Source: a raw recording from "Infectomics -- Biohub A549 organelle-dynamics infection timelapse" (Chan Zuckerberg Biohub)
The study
The archive films live human A549 lung adenocarcinoma cells carrying fluorescent reporters, uninfected or infected with a flavivirus, by light-sheet fluorescence and label-free microscopy. With this marker there are 45 dengue fields (MOI 5, five wells) and 9 uninfected control fields (one well).

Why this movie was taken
It is one field, from well B2, of this systematic collection; it was not chosen for what it shows and may be uneventful. Cells were given dengue virus at MOI 5. Left panel, fluorescence: green is G3BP1, a cytosolic protein that gathers in stress granules; magenta is pAL40, a viral infection reporter. From general knowledge, not the record, sensors of this kind are anchored in the endoplasmic reticulum and move into the nucleus once cut by the viral protease. Right panel: label-free phase of the same field, one plane. 67 frames, 30 min apart, from 5 h to 38 h after infection (taking the archive's 'hours post perturbation' as the first frame); 0.227 µm per pixel. Fluorescence is a projection that may not span the cells' whole depth, shown at fixed contrast with gamma 0.7; the brightest parts can saturate. Bleaching, drift and focus are uncorrected. Fields of one well can overlap.

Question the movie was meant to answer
Do the distributions of G3BP1 and the infection reporter, and the cells' shape, number and survival, change over this period, and if so when and in which cells?

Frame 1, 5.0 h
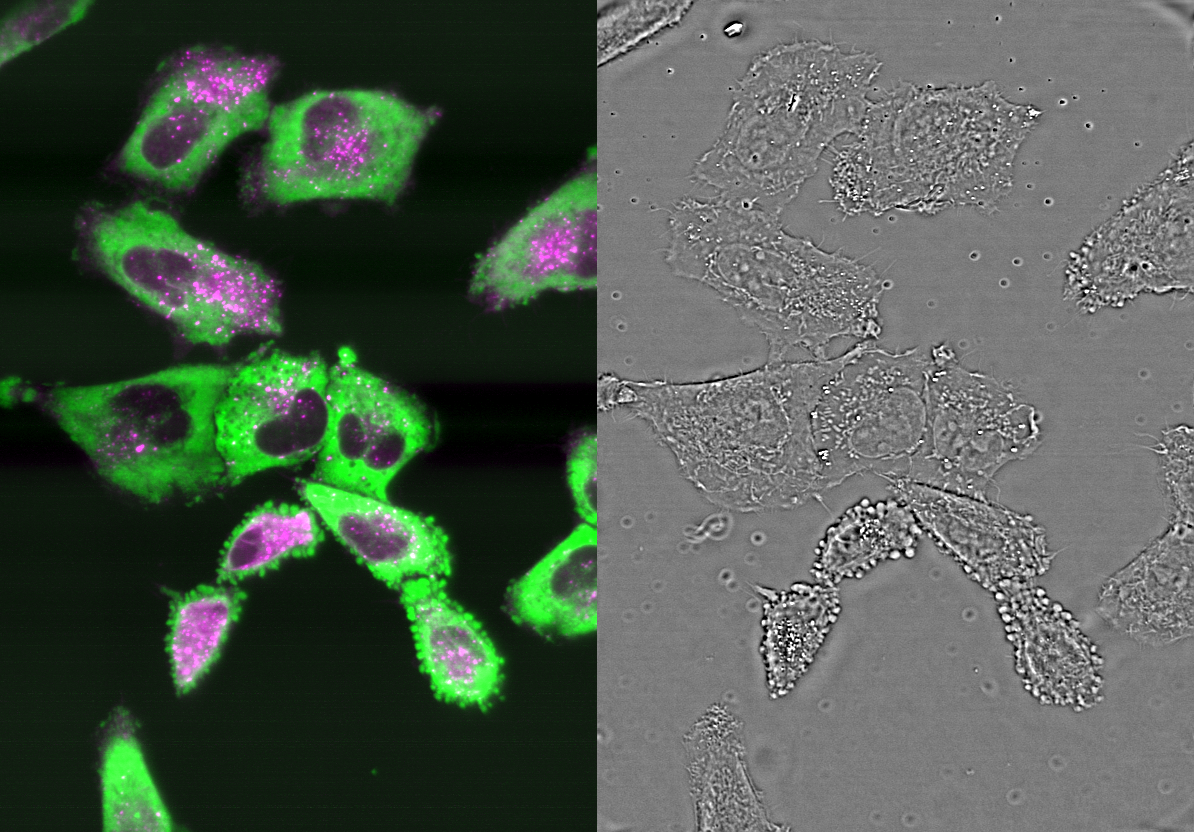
These are A549 lung epithelial cells, each carrying two reporters that follow the contest between dengue virus and the host cell. G3BP1 is an RNA-binding protein that normally stays dissolved in the cytosol. When stress kinases such as PKR, which senses double-stranded RNA, halt translation, G3BP1 condenses with stalled mRNAs into stress granules. In other work, flaviviruses often suppress this response. The pAL40 reporter should stay on the endoplasmic reticulum until the viral NS2B-NS3 protease cuts it, after which it would build up in the nucleus, so it reports viral polyprotein being made and processed.

At 5 h neither response is evident. G3BP1 fills the cytoplasm evenly and is excluded from the nuclei, with no granules. Nuclei remain dark for pAL40, which lies mostly in perinuclear puncta; the few spots over nuclei may sit above or below them in the projection. The puncta may be reporter in vesicles or lysosomes rather than reticular ER, and their abundance varies between cells.

Most cells are spread and attached, one with two nuclei or a deeply lobed one. Several smaller cells are ringed by G3BP1-filled blebs, so their cortex is detaching from the membrane. They could be respreading after division or under stress; death is not yet shown.

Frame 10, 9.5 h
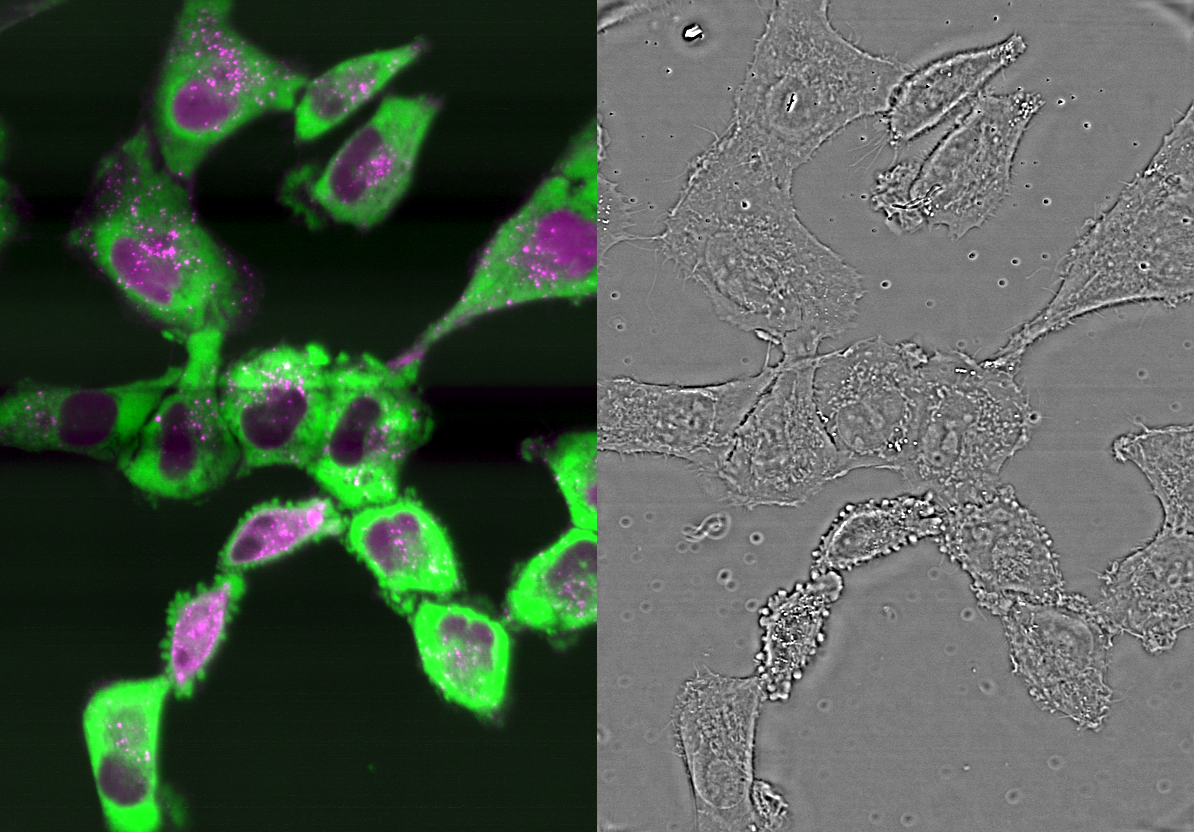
Infected cells are probably starting to cut the pAL40 reporter. In the two large cells at the upper left and the one at the right edge, formerly dark nuclei fill with diffuse pAL40 from about 7–8 h, while puncta persist in the cytoplasm. Diffuse filling fits a released fragment being imported better than puncta overlying the nucleus. Slow import of uncut reporter is unlikely, because uninfected cells' nuclei stay about as dim as their cytoplasm over the same hours. A similar ER-anchored dengue protease reporter also begins entering nuclei about 8 h after infection in other cells [PMC9640912]. The signal is still modest, and nuclei elsewhere brighten less, so protease activity is probably low and uneven.

The cells still cycle: between 7 and 8 h two spread cells are each replaced by a pair of smaller cells, evidently daughters, which respread by 9.5 h. Nuclear envelope breakdown could admit reporter there, but the upper-left cells brighten without visibly dividing.

G3BP1 remains diffuse, with no convincing granules. Two blebbing cells calm and flatten, so blebbing was reversible for them; the two small pAL40-rich cells keep blebbing without lysing. The apparently binucleate cell now shows one elongated nucleus, favouring a lobed one.

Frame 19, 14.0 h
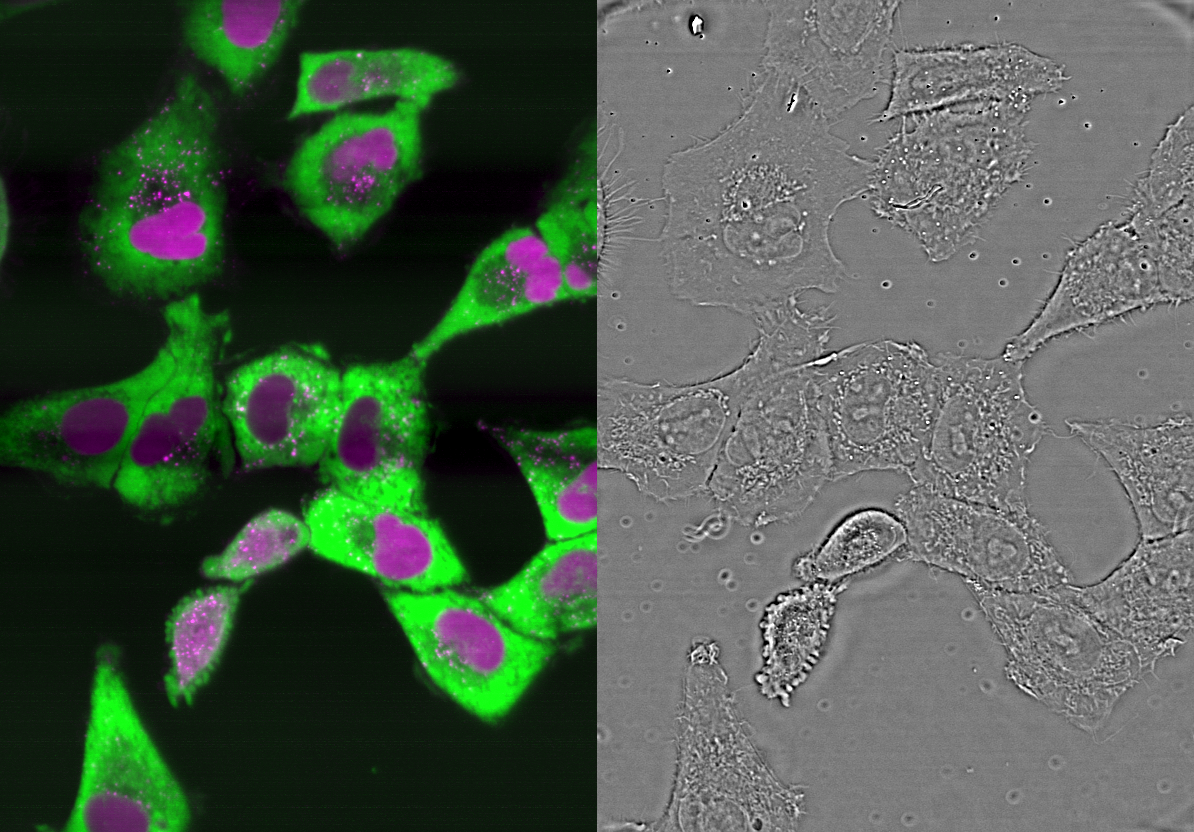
Viral protease activity is probably now rising across much of the field, because pAL40 accumulates in nuclei that held little at 9.5 h while the cytoplasm dims. The two upper-left cells and the lower chain of spread cells brighten progressively without dividing, so envelope breakdown is not required. The central pair and their left neighbours lag, probably reflecting asynchronous infection or different reporter levels. Uninfected cells show no such nuclear build-up at this age, which argues against slow import of uncut reporter.

The right-edge cell divides between 11 and 12 h despite its pAL40-filled nucleus, so this level of reporter activation does not block mitosis. The daughters' nuclei are fainter at 12 h and refill by 13 h, fitting renewed import of already soluble reporter. Both daughters' nuclei are misshapen: one is deeply lobed and its sister's is in separate rounded pieces, possibly from faulty chromosome segregation or envelope reassembly. Uninfected cells also include some with lobed or multiple nuclei, so a viral cause is unsupported.

G3BP1 stays cytosolic without convincing granules. One small blebbing cell becomes smooth, compact and phase-bright while its partner still blebs; neither has visibly lysed.

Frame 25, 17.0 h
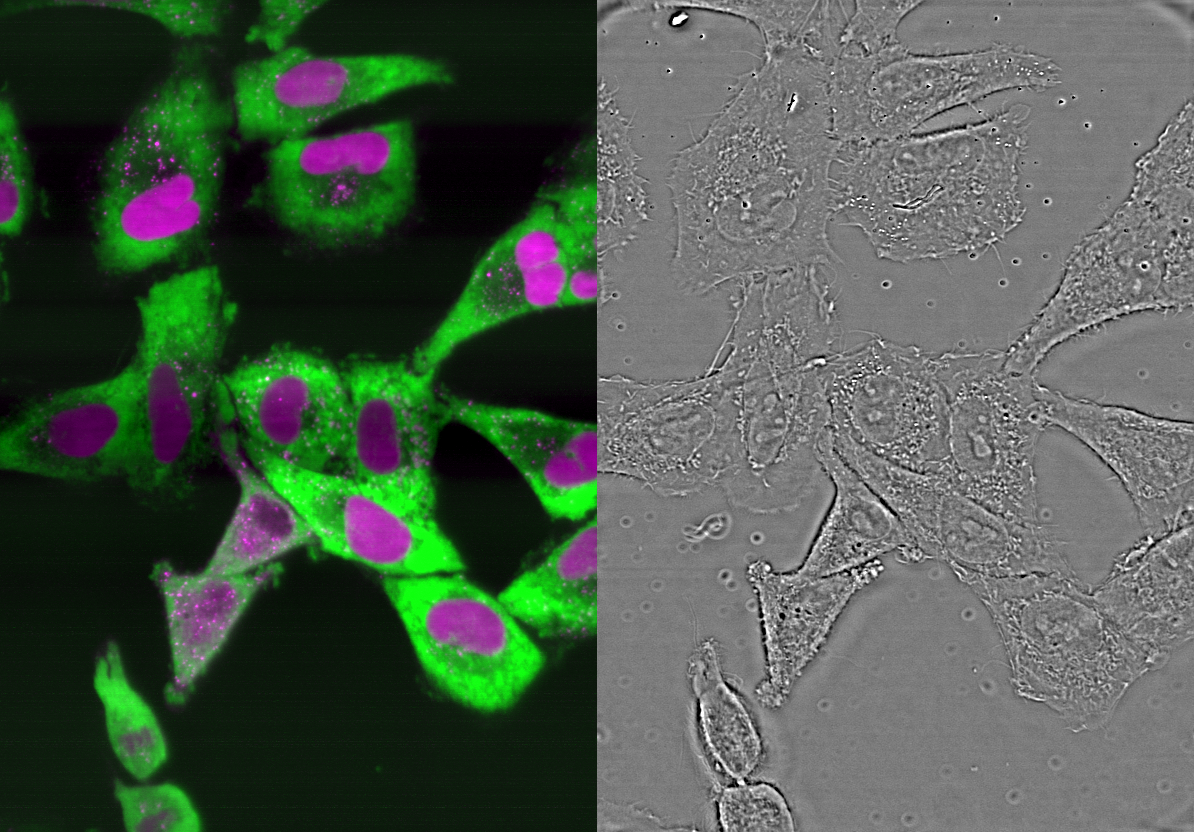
The infected culture is still viable and proliferating, and protease reporting continues to rise unevenly. The upper-centre cell's nucleus gains pAL40 while its puncta gather in the nuclear concavity, probably around the centrosome and Golgi, as expected for endosomes or lysosomes. The multilobed daughter also brightens; the central pair and their left neighbour gain little, so the cells' asynchrony persists.

The lower-left cell, its nucleus already holding some pAL40, rounds by 16.5 h, when the nuclear signal disperses through the cell and a dark central band suggests aligned chromosomes. By 17 h two daughters have formed, with only weak nuclear pAL40 so far.

The two small blebbing cells recover: one resumes blebbing at 14.5 h and smooths again, then both spread into angular, attached cells, so its compact shape at 14 h was not a step toward death. The upper one's nucleus stays darker than its pAL40-rich cytoplasm, consistent with little cleavage despite abundant reporter.

G3BP1 remains diffuse; translation stress has not produced visible granules.

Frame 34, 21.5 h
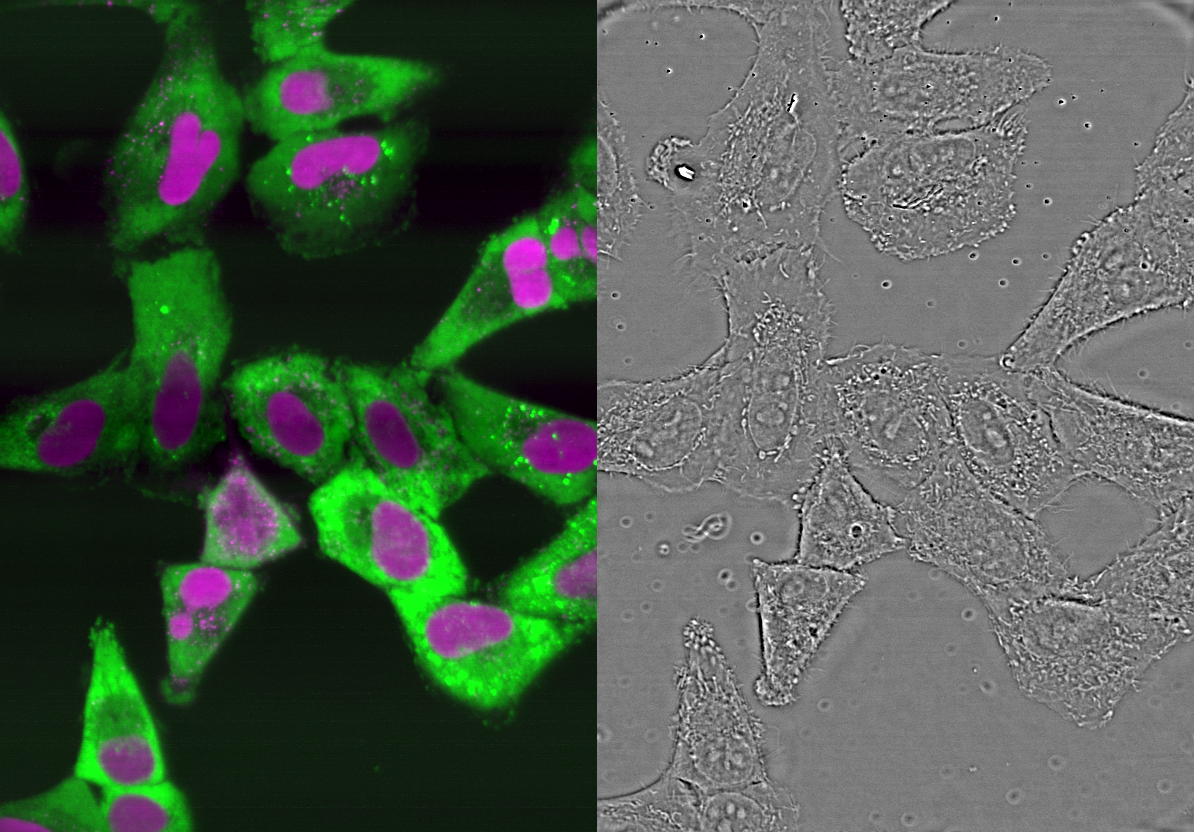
Some cells now mount a visible stress-granule-like response: G3BP1, diffuse until 18.5 h, condenses by 19 h into scattered bright foci in the upper-centre cell and its counterpart at the right edge. By 20 h the right-edge member of the lower chain holds foci too, and by 20.5 h so does the sister of the multilobed daughter. The foci persist to 21.5 h and become more perinuclear in the upper-centre cell. Uninfected cells show no comparable foci at this age, so infection is the likely trigger. Viral double-stranded RNA may be activating PKR and stalling translation, but it can also activate RNase L, whose G3BP1-containing bodies look similar in A549 cells [PMC13426940]; G3BP1 alone cannot tell them apart. Reporter cleavage does not predict the response: the pAL40-bright upper-left and multilobed cells remain granule-free, perhaps because dengue suppresses assembly there, while a dim-nucleus cell left of the central pair forms one or two foci by 20.5–21 h.

The lower of the two formerly blebbing cells fills its nucleus with pAL40 from 18 h as its cytoplasmic reporter falls, supporting release and import. A smaller pAL40-filled body beside it could be a micronucleus or nuclear lobe. Its partner's reporter remains largely cytoplasmic. The new lower-left daughters respread and refill their nuclei; no cell visibly lyses.

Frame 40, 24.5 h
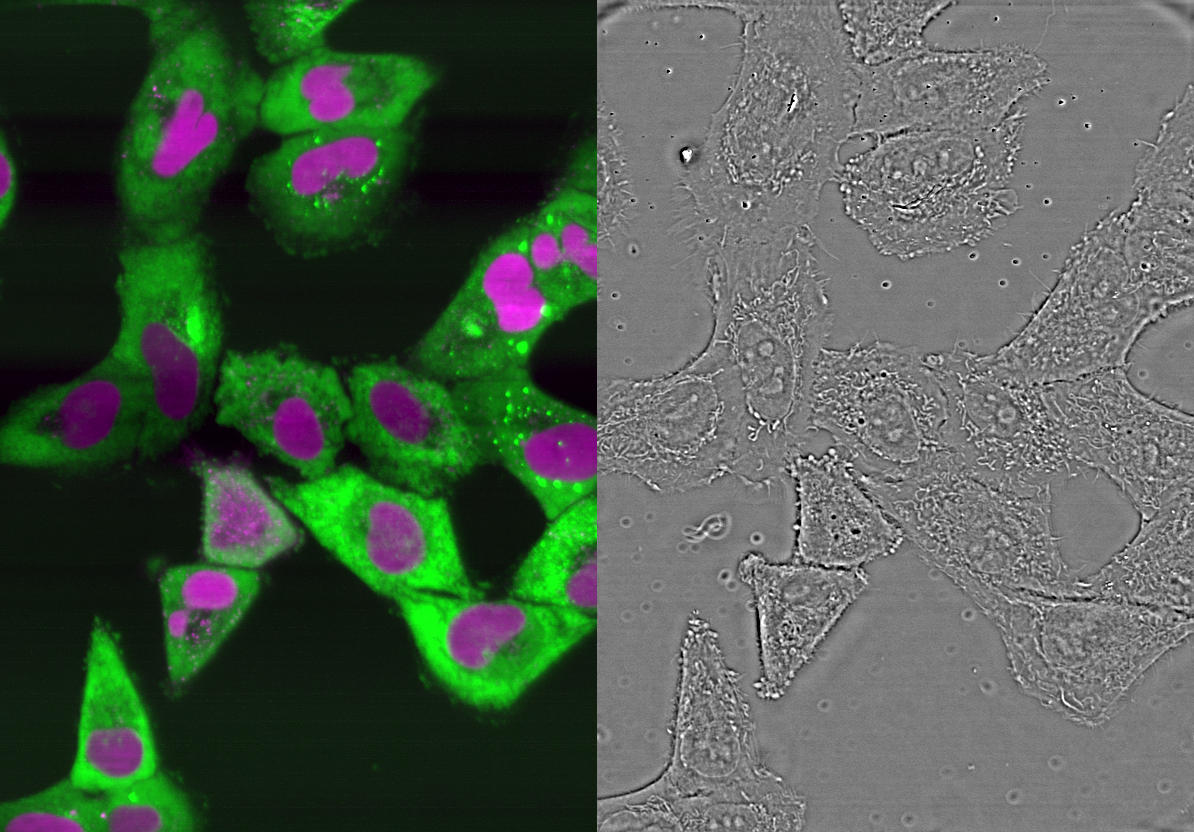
The granule response is spreading to more cells, and granules already formed persist, so at least some cells hold their G3BP1 condensed for hours instead of cycling rapidly in and out of it, probably under sustained translational stress. The multilobed daughter, with one of the strongest nuclear pAL40 signals, keeps mostly diffuse G3BP1 through 23.5 h, then shows many foci by 24 h, some beside its nucleus; its sister had foci from 20.5 h. This weakens my earlier idea that dengue was blocking assembly there; assembly was at least only delayed. Its abruptness fits threshold-like condensation of G3BP1 with mRNA.

The dim-nucleus cell left of the central pair builds an elongated juxtanuclear G3BP1 patch from about 22 h, while its one or two round foci lie apart from it and disappear by 23 h. The patch therefore does not visibly arise from those foci clustering; it could be G3BP1 gathering around perinuclear membranes, where dengue replicates, but neither reporter shows this. The upper-centre and right-edge cells retain foci.

The upper-left cell, the central pair and the upper cell of the G3BP1-rich lower chain remain without clear granules, although that chain's right-edge member is granular, so neither pAL40 cleavage nor G3BP1 abundance alone predicts the response. PKR activation remains plausible but untested.

No cell visibly divides or dies; granule-bearing cells remain attached and spread.

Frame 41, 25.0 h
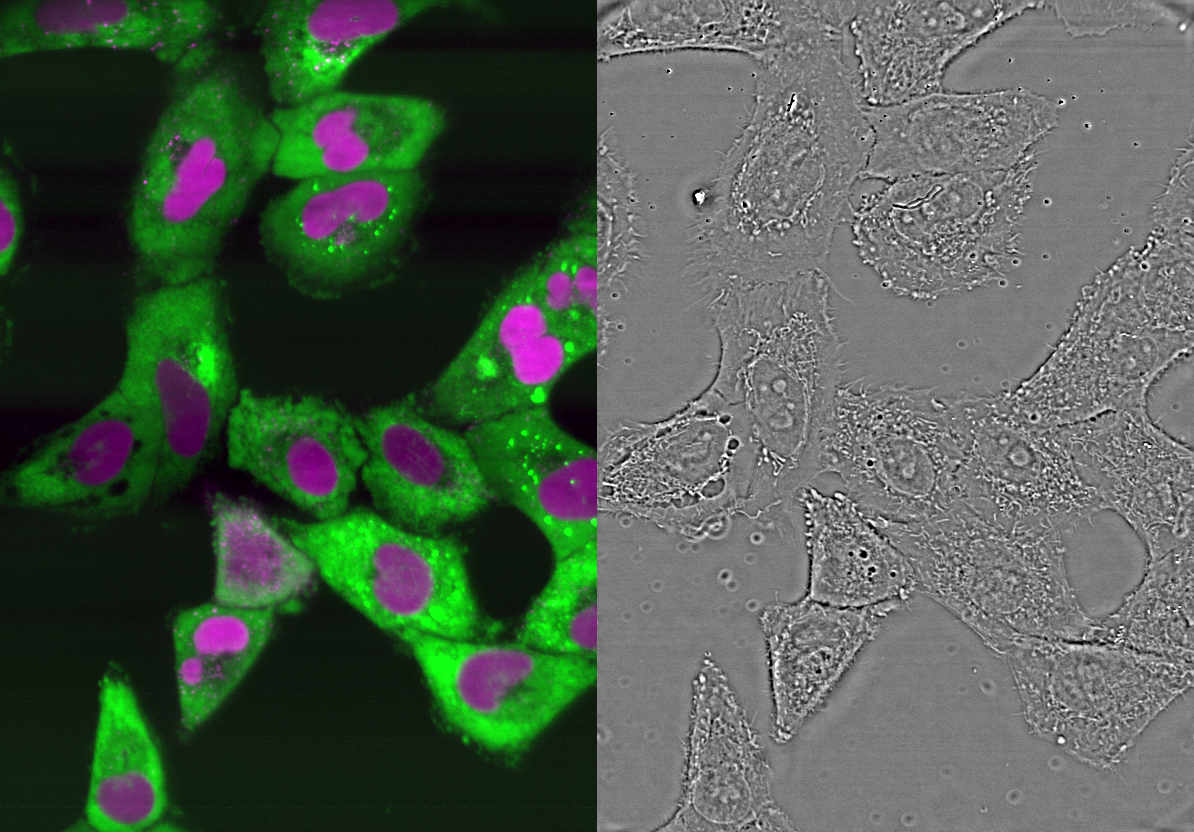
The stress-granule response now reaches the upper cell of the G3BP1-rich lower chain. This cell, still essentially diffuse at 24.5 h, holds many rounded G3BP1 foci throughout its cytoplasm by 25 h, joining its right-edge neighbour, which was already granular. Neighbouring cells' foci are equally sharp at both times, so a focus change is an unlikely cause. Like the multilobed daughter, this cell was late rather than resistant, and condensation within one 30 min interval again fits a threshold. Its nuclear pAL40 barely changes, so no jump in reporter cleavage accompanies assembly. The existing granules persist in the multilobed, right-edge and upper-centre cells.

A second change appears in the cell at the far left, beside the dim-nucleus cell: large round vacuoles form around its nucleus, excluding G3BP1 and outlined in phase. They could be swollen endosomes, macropinosomes or dilated ER; a stressed or early cytopathic state is possible, but the cell remains attached.

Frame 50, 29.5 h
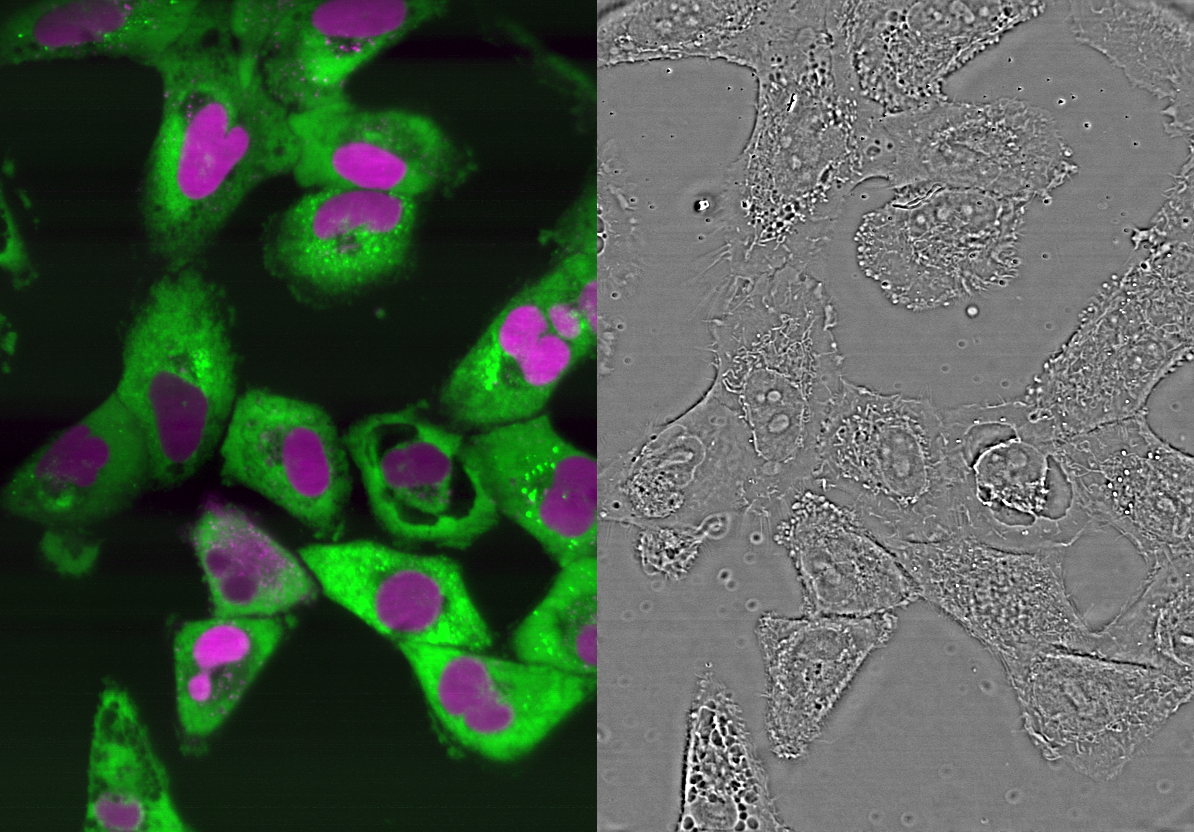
Infected cells now go through episodes of vacuolation that some can reverse. The far-left cell's vacuoles merge into large G3BP1-free spaces around its nucleus by 25.5–26 h, shrink by 27 h and are largely gone by 27.5 h, so they were not a step to immediate lysis. The right-edge member of the lower chain loses its granules, vacuolates at 28–28.5 h, clears and shows small G3BP1 foci by 29.5 h. The right member of the central pair forms similar spaces by 29 h, fused into crescents by 29.5 h; a cell at the top turns foamy at 28.5–29 h, the lower-left cell from 29 h and the upper-left cell by 29.5 h. Swollen ER or endosomes, or fused macropinosomes, could explain this; Zika virus causes ER-derived vacuolation in other cells [PMC6971992], but neither reporter identifies these membranes or proves a viral cause.

Stress granules also prove reversible. The left member of the central pair condenses many G3BP1 foci by 26.5–27 h and is nearly diffuse by 29 h, which qualifies my earlier contrast with rapid cycling. Coarse foci in the multilobed and upper-centre cells give way to finer perinuclear ones, while the right-edge cell keeps its granules. Some cells may be resuming translation; others stay stressed.

